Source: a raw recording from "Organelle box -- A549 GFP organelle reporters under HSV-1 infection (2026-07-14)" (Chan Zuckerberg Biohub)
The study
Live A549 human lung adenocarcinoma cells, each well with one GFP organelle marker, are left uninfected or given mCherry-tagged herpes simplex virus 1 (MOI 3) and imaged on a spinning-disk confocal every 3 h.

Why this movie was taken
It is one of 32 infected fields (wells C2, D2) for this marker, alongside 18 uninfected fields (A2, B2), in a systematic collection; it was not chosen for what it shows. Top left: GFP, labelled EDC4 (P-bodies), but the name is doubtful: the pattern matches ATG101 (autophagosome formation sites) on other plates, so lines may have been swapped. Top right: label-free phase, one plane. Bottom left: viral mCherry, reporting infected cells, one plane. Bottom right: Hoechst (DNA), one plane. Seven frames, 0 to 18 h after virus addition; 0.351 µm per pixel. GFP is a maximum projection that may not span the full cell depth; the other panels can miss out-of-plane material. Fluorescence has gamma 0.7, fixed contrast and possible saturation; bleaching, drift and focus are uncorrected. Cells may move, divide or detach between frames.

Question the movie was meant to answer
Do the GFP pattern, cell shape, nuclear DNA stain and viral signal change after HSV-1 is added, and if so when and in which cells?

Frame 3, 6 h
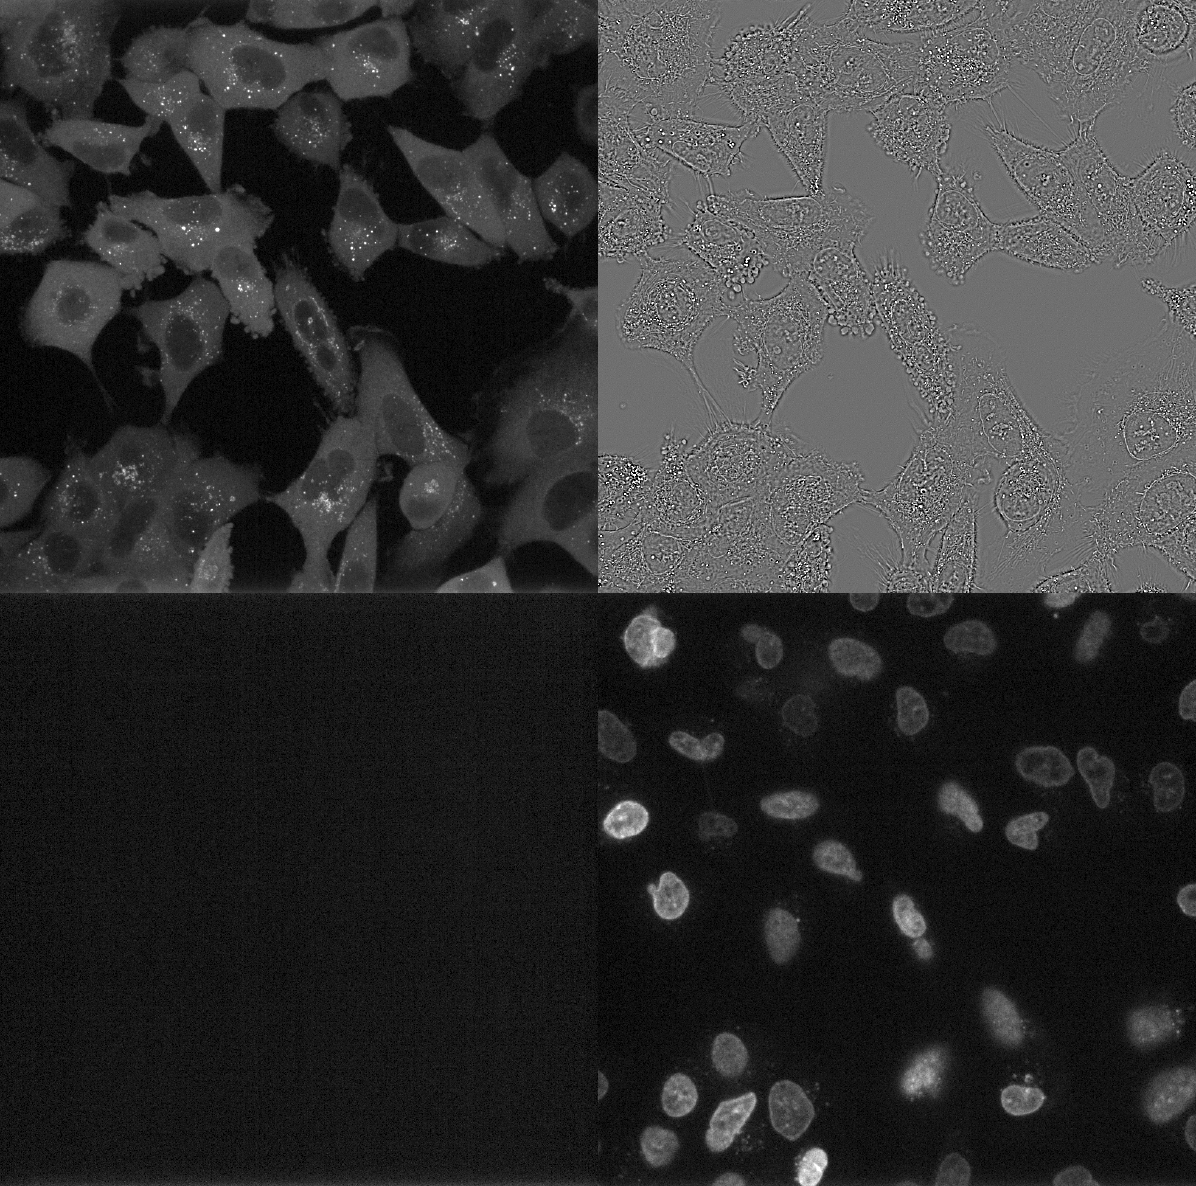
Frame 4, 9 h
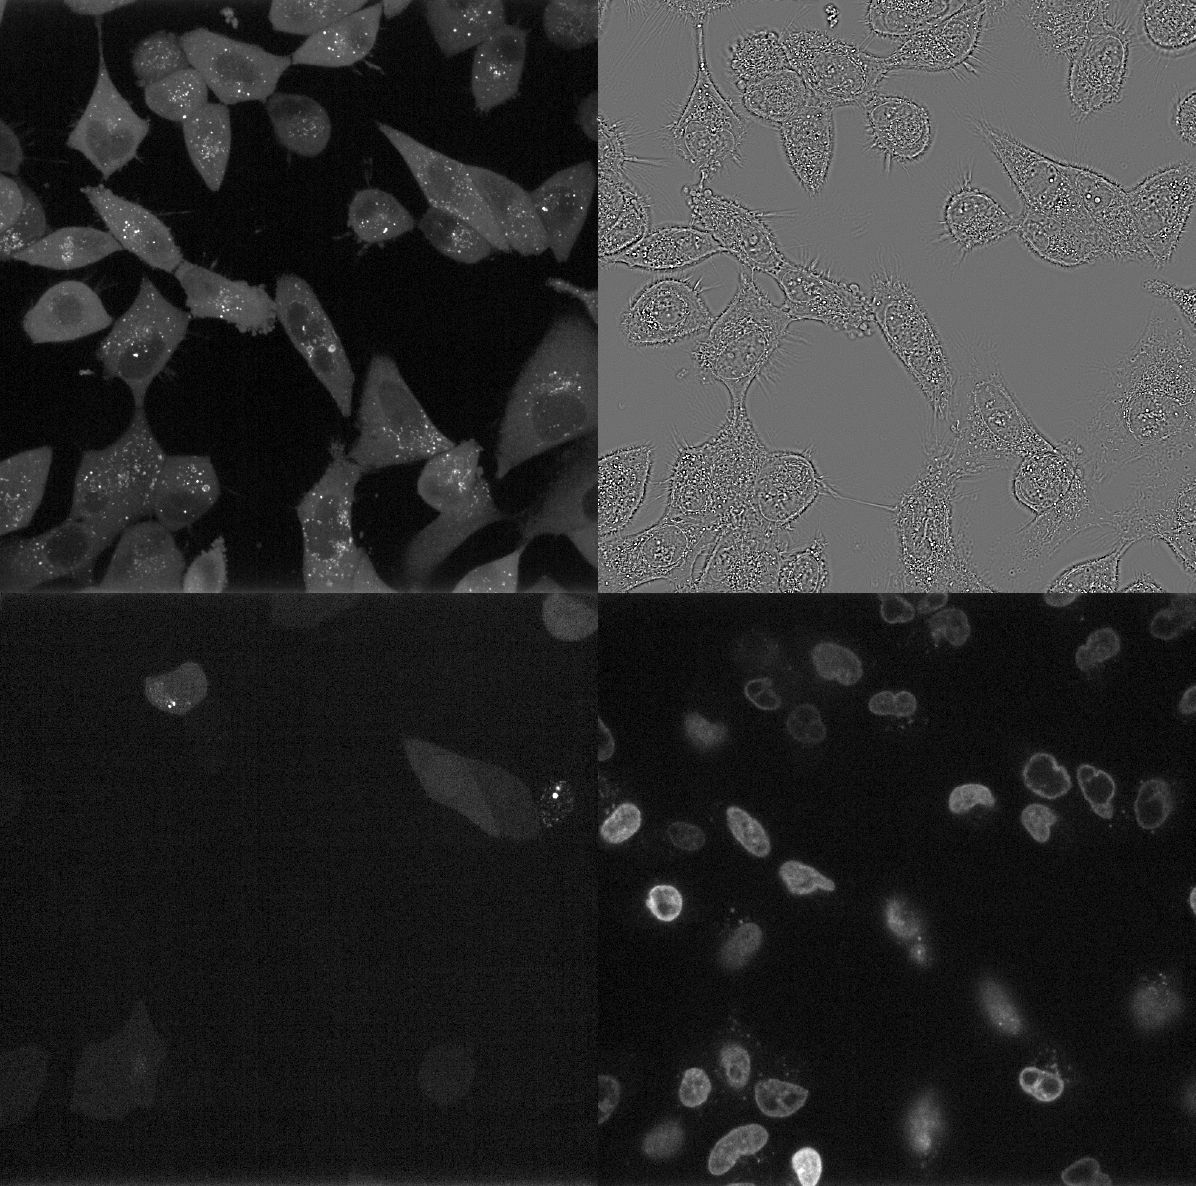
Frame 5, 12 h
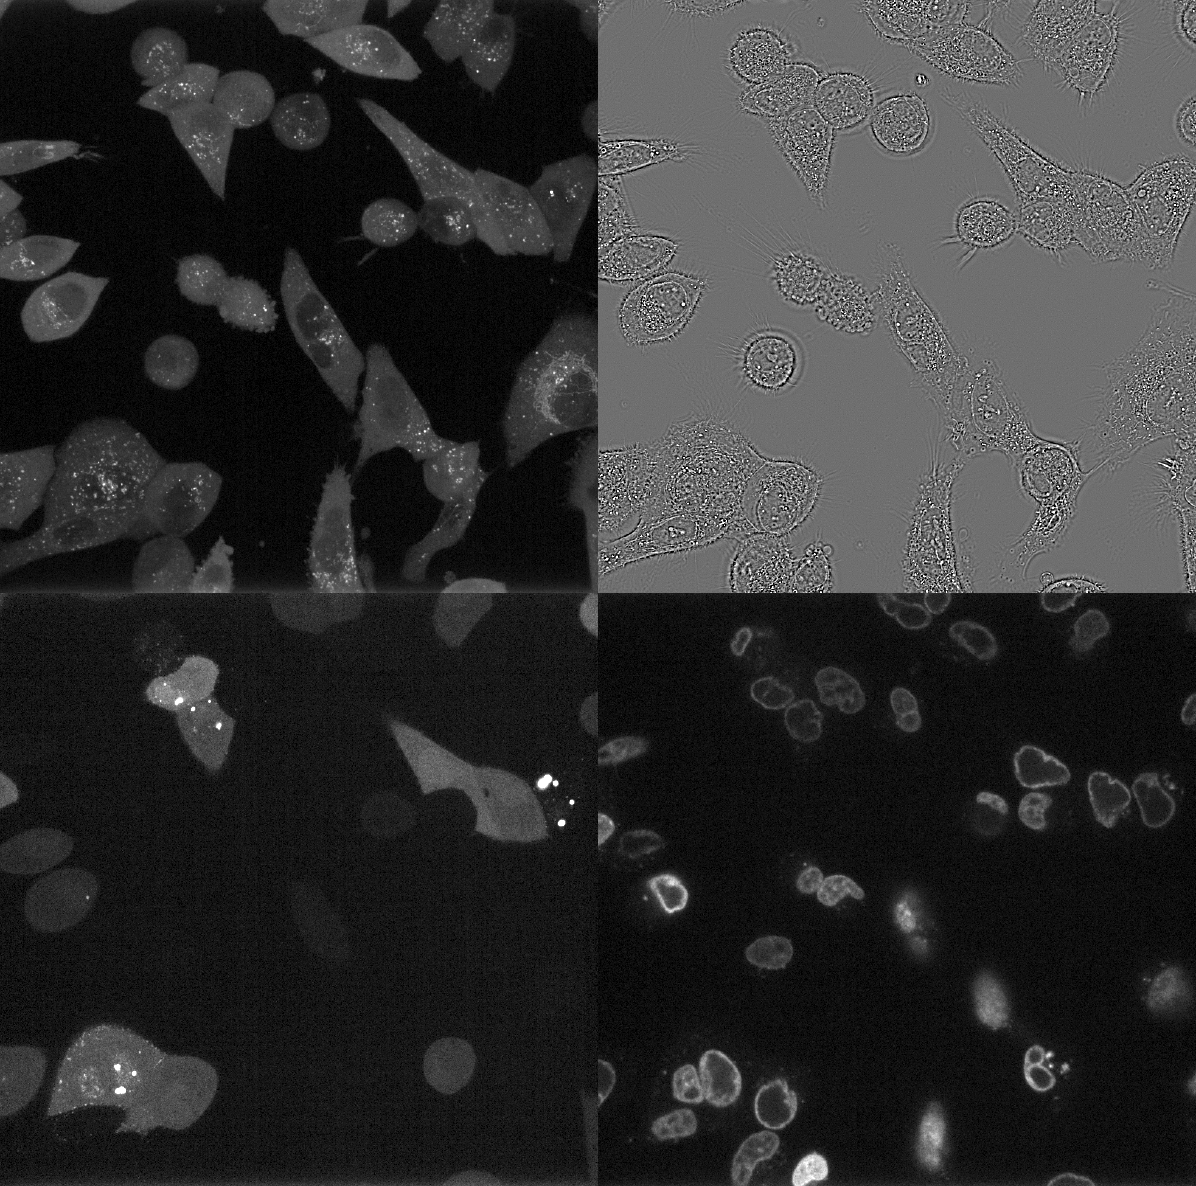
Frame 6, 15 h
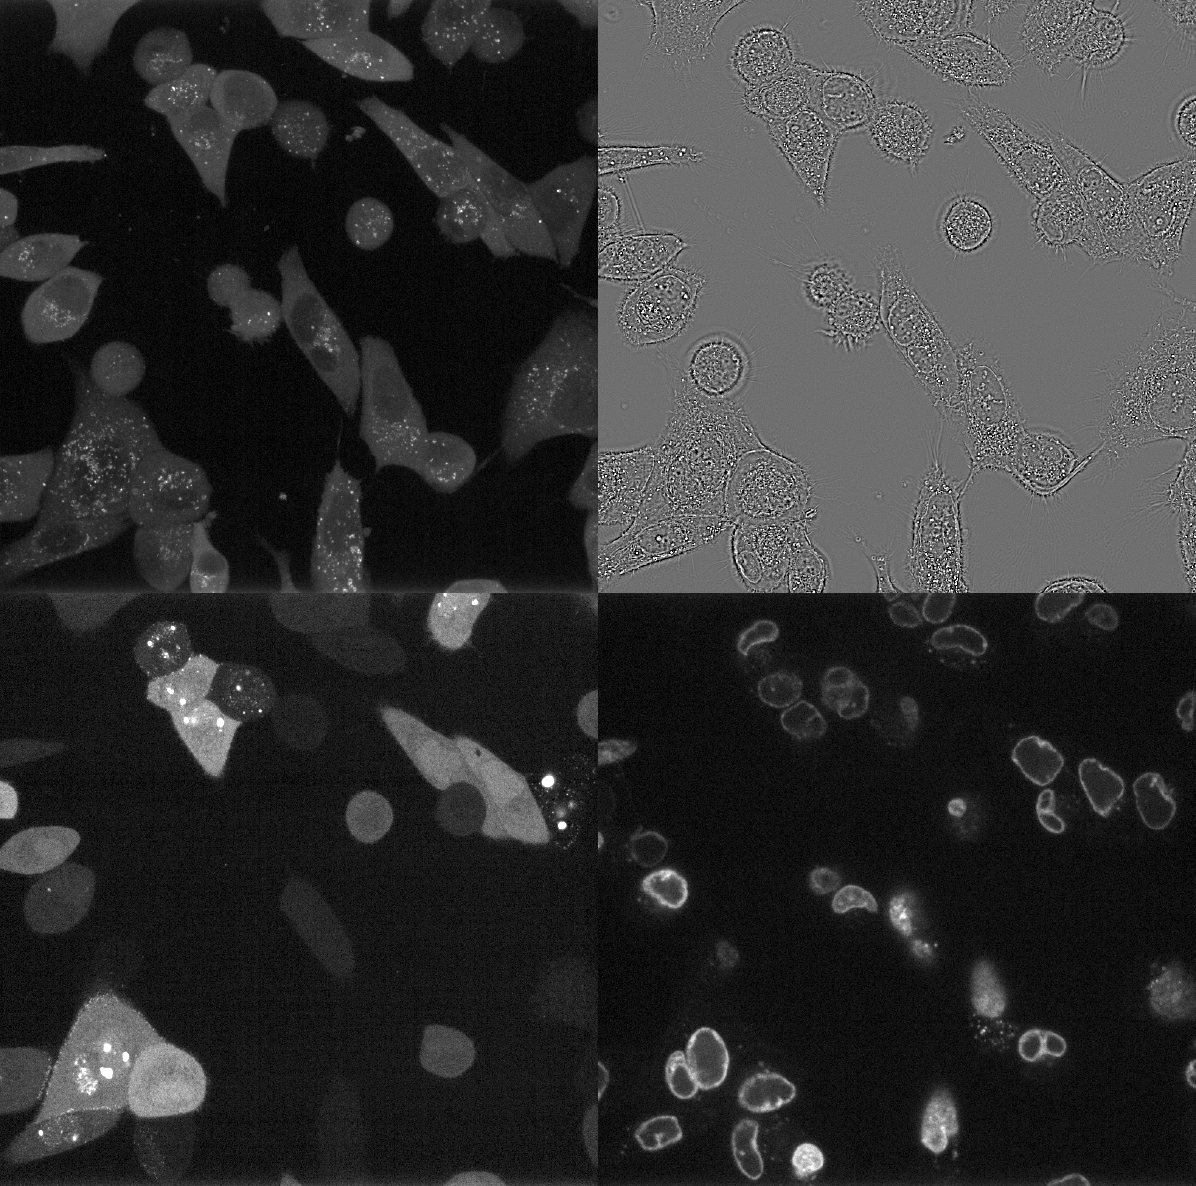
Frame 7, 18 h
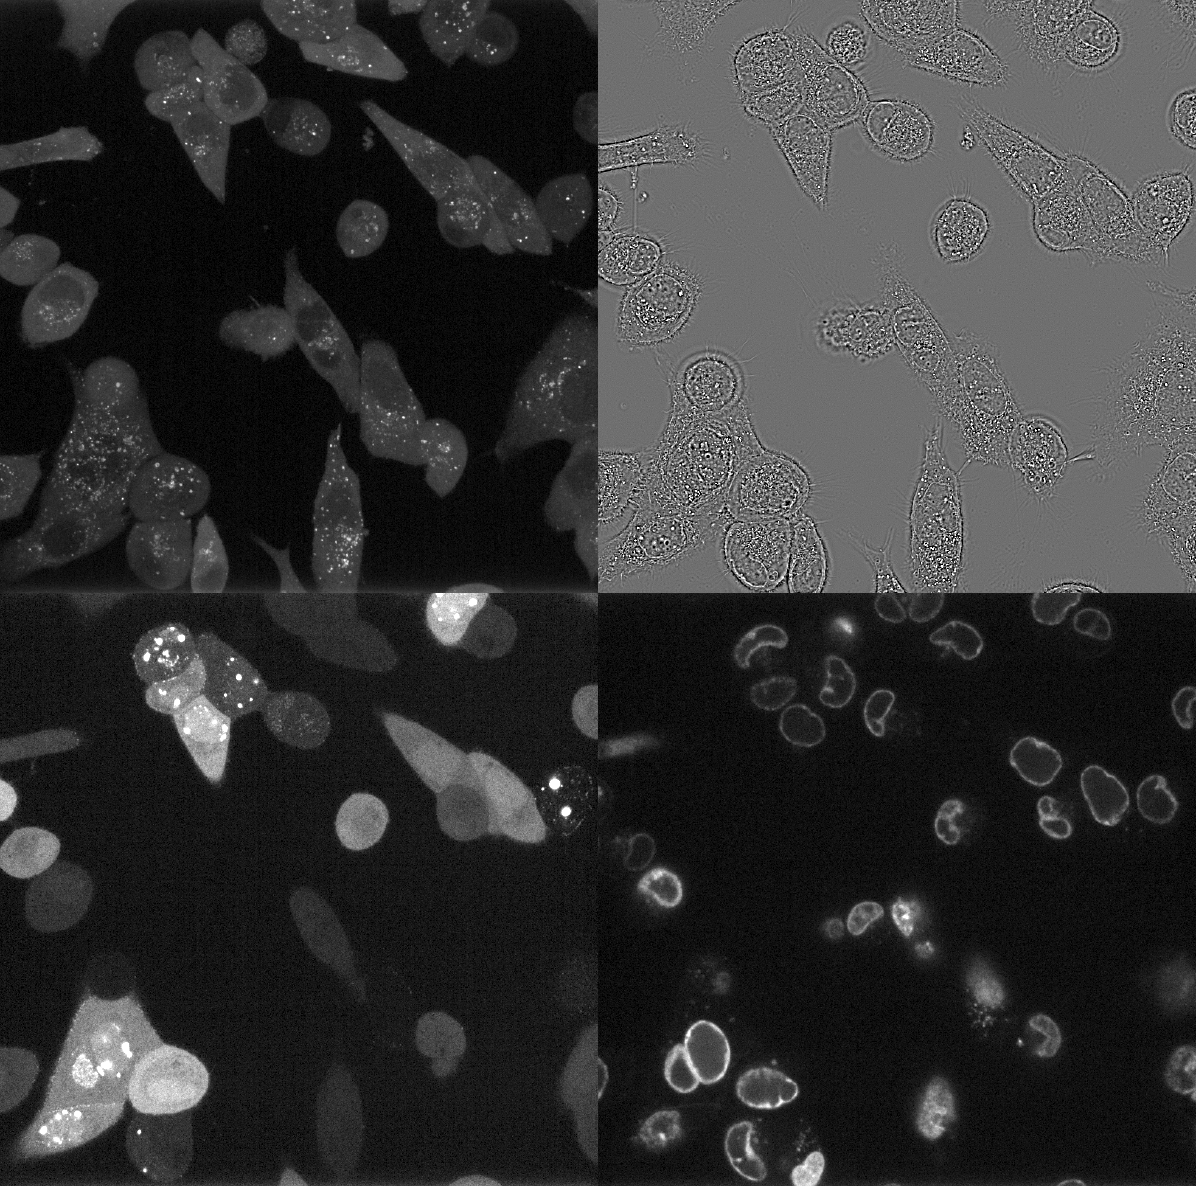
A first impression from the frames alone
Infected cells fall into two reporter states: nuclear specks with little diffuse signal, or diffuse signal with few or no specks. Seen: the cell beside the elongated pair shows bright specks and almost no diffuse mCherry from 9 to 18 h, and two rounded upper-cluster cells do the same from 15 h. The elongated pair touching the first of these is diffusely bright with essentially no bright specks throughout, and the free sphere brightens without them. Other cells, such as the lower-left cell, have both. Diffuse level therefore does not predict speck load, and a simple early-to-late sequence does not explain the split. Known: tagged VP26 can aggregate into nuclear foci. Inference: cells may differ in the ratio of tagged protein to its nuclear binding partners, in cell-cycle or host state, or in viral genome variants within the stock (for example, virus in which the mCherry is differently fused or cleaved).

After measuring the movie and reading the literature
Viral red tag clumps in some cells only
In cultures given one red-tagged herpesvirus, some infected cells gather red protein into bright nuclear clumps while others, equally bright and equally changed, fill evenly with red and show no clump in the plane imaged; the cause is untested.

What cannot be settled comes first. The tagged viral gene is unnamed, and no sequence, plaque or z-stack exists here, so the reason cells differ is untested. The one indirect test of inheritance, whether speckled cells neighbour one another, was not significant (6 pairs, 3.4 expected, p=0.11).

What is seen is solid in outline. Tagged herpesvirus capsid protein often clumps in the nucleus (PMC3432071). The cell beside the elongated pair carries intense foci inside its Hoechst rim from 9 to 18 h while its diffuse signal stays at or below 0.065 of full scale; the pair climbs to 0.31 and 0.36 with nothing above noise, although its DNA is pushed to the nuclear rim at least as strongly. Among well-imaged infected nuclei in four fields and two wells, 19 of 46 tracks show specks at some time and 27 do not. Of 422 uninfected nucleus-frames none does.

The first reader's two states need narrowing. Low diffuse signal does not define a state: in most speckled cells, including both rounded cells of the upper cluster, it rises with time, and final levels do not differ between classes. Only two tracked cells stay speckled and dim. The better division is specks present or absent, over a diffuse signal that builds up in both. Even that is statistically clear only when fields are pooled; two fields alone barely prefer two groups by speck/diffuse ratio.

A second feature follows the division: puncta well away from the nucleus occur in 20 of 32 speckled tracks but 16 of 85 smooth ones. Failure of the tag to enter particles would explain this, whether because some genomes make free mCherry or because the cell lacks capsid partners. These two are about equally likely.

Could the imaging produce it? Partly. mCherry is one plane, with gamma and saturation. Artificial specks in smooth nuclei are found in 96-100% up to diffuse 0.35, but 66-81% above. Real specks are re-detected in only 50-71% of later frames, and speckled nuclei have larger outlines (p=0.006), so focus contributes. About 4 of the 27 well-imaged smooth tracks should be missed speck cells, if misses are independent; in the full set 12-21 of 63-71. The nuclear/perinuclear ratio gave conflicting answers.

Nuclear aggregates in a fraction of cells are already published, and mixed plaques are known for VP26-tagged PRV (PMC4664988). What I did not find in print is the smooth, aggregate-free class at equal reporter level beside speckled cells in one stock. Plaque purification, sequencing and VP5-stained z-stacks would decide.

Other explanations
1. One genotype, with cell-to-cell differences in late capsid-protein supply, cell state or stochastic aggregate nucleation (about 38%). For: published VP26 fusions aggregate in only a fraction of nuclei, depending on cell type and time (PMC3432071); no significant clustering. Against: the smooth cells have late-stage nuclei and 19 of 27 well-imaged ones also lack puncta. Not separable from the best guess with these data.

2. Single plane, saturation and focus as the whole explanation (about 17%; certainly part of it). For: re-detection 50-71%; larger outlines in speck-positive nuclei (p=0.006); loss of sensitivity above diffuse 0.35. Against: about 4 of 27 well-imaged speck-less tracks expected by this, and in-plane detection is 96-100% below 0.35. The estimate assumes misses are independent between frames, which may be wrong.

3. Early-to-late sequence alone (about 3%). It explains why many speck cells start dim and fill later, not the pair that is late and never speckled.

4. Bleed-through, autofluorescence or debris (about 2%). Against: no speck calls in uninfected nuclei, no signal before about 9 h in the main movie, large foci inside the Hoechst rim, and no general match with GFP puncta.

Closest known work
Nearest: PMC3432071 (opened, passages read). HSV-1 VP26 fusions form nuclear aggregates depending on tag, position, cell type and time; cells scored as none, single capsids, grainy or aggregates, with aggregates in 25% of nuclei at 6 h and 70% at 10 h for a GFP fusion. Same: tagged-protein nuclear aggregates in a fraction of cells. Left as new: smooth whole-cell reporter at equal level without aggregates, beside speckled cells in one stock, followed live, with puncta varying together with nuclear specks. Only passages were read, so full coverage there is not excluded.

PMC4664988 (opened, passages read): VP26 fusions including mCherry in PRV aggregate to varying degrees; reconstituted PRV stocks gave mixed plaque sizes with suspected compensatory mutations near UL35. Same: mixed stocks are plausible. Differs: plaque size in PRV, not smooth versus speckled cells.

PMC5977239 (opened, passages read): VP26-mNeonGreen HSV-2, stable and without aggregation. No two-class pattern in the passages read.

PMC7948757 (opened, passages read): reporter staging (ICP0, gC) and VP26/gM imaging at MOI 3; stages are sequential.

PMC6570482 (opened, passages read): about 100-fold ICP4 variation, diffuse then focal as successive stages; different protein.

PMC5138200 (opened, passages read): fluorescent HSV-1 recombinants mixed on purpose to count genomes per cell; colours, not localisation.

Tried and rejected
Two groups in diffuse level in the last frames: not supported (BIC 105 for one component, 111 for two). Onset time: no difference (p=0.24-0.32). Weaker nuclear remodelling in smooth cells: not at matched diffuse (p>0.25), slight when pooled (1.45 vs 1.60, p=0.04). Clustering: p=0.11 overall, 0.03 in the main movie alone. Nuclear/perinuclear ratio: inconsistent between median and mean. Possible leakage of nuclear specks into the perinuclear puncta count: checked with a ring more than 9 px from any nucleus, and the association stays. Detection loss in bright nuclei: checked with artificial specks. A first bimodality script failed on a column name and was rerun. Segmentation misses out-of-focus nuclei and merges some; many tracks are short.

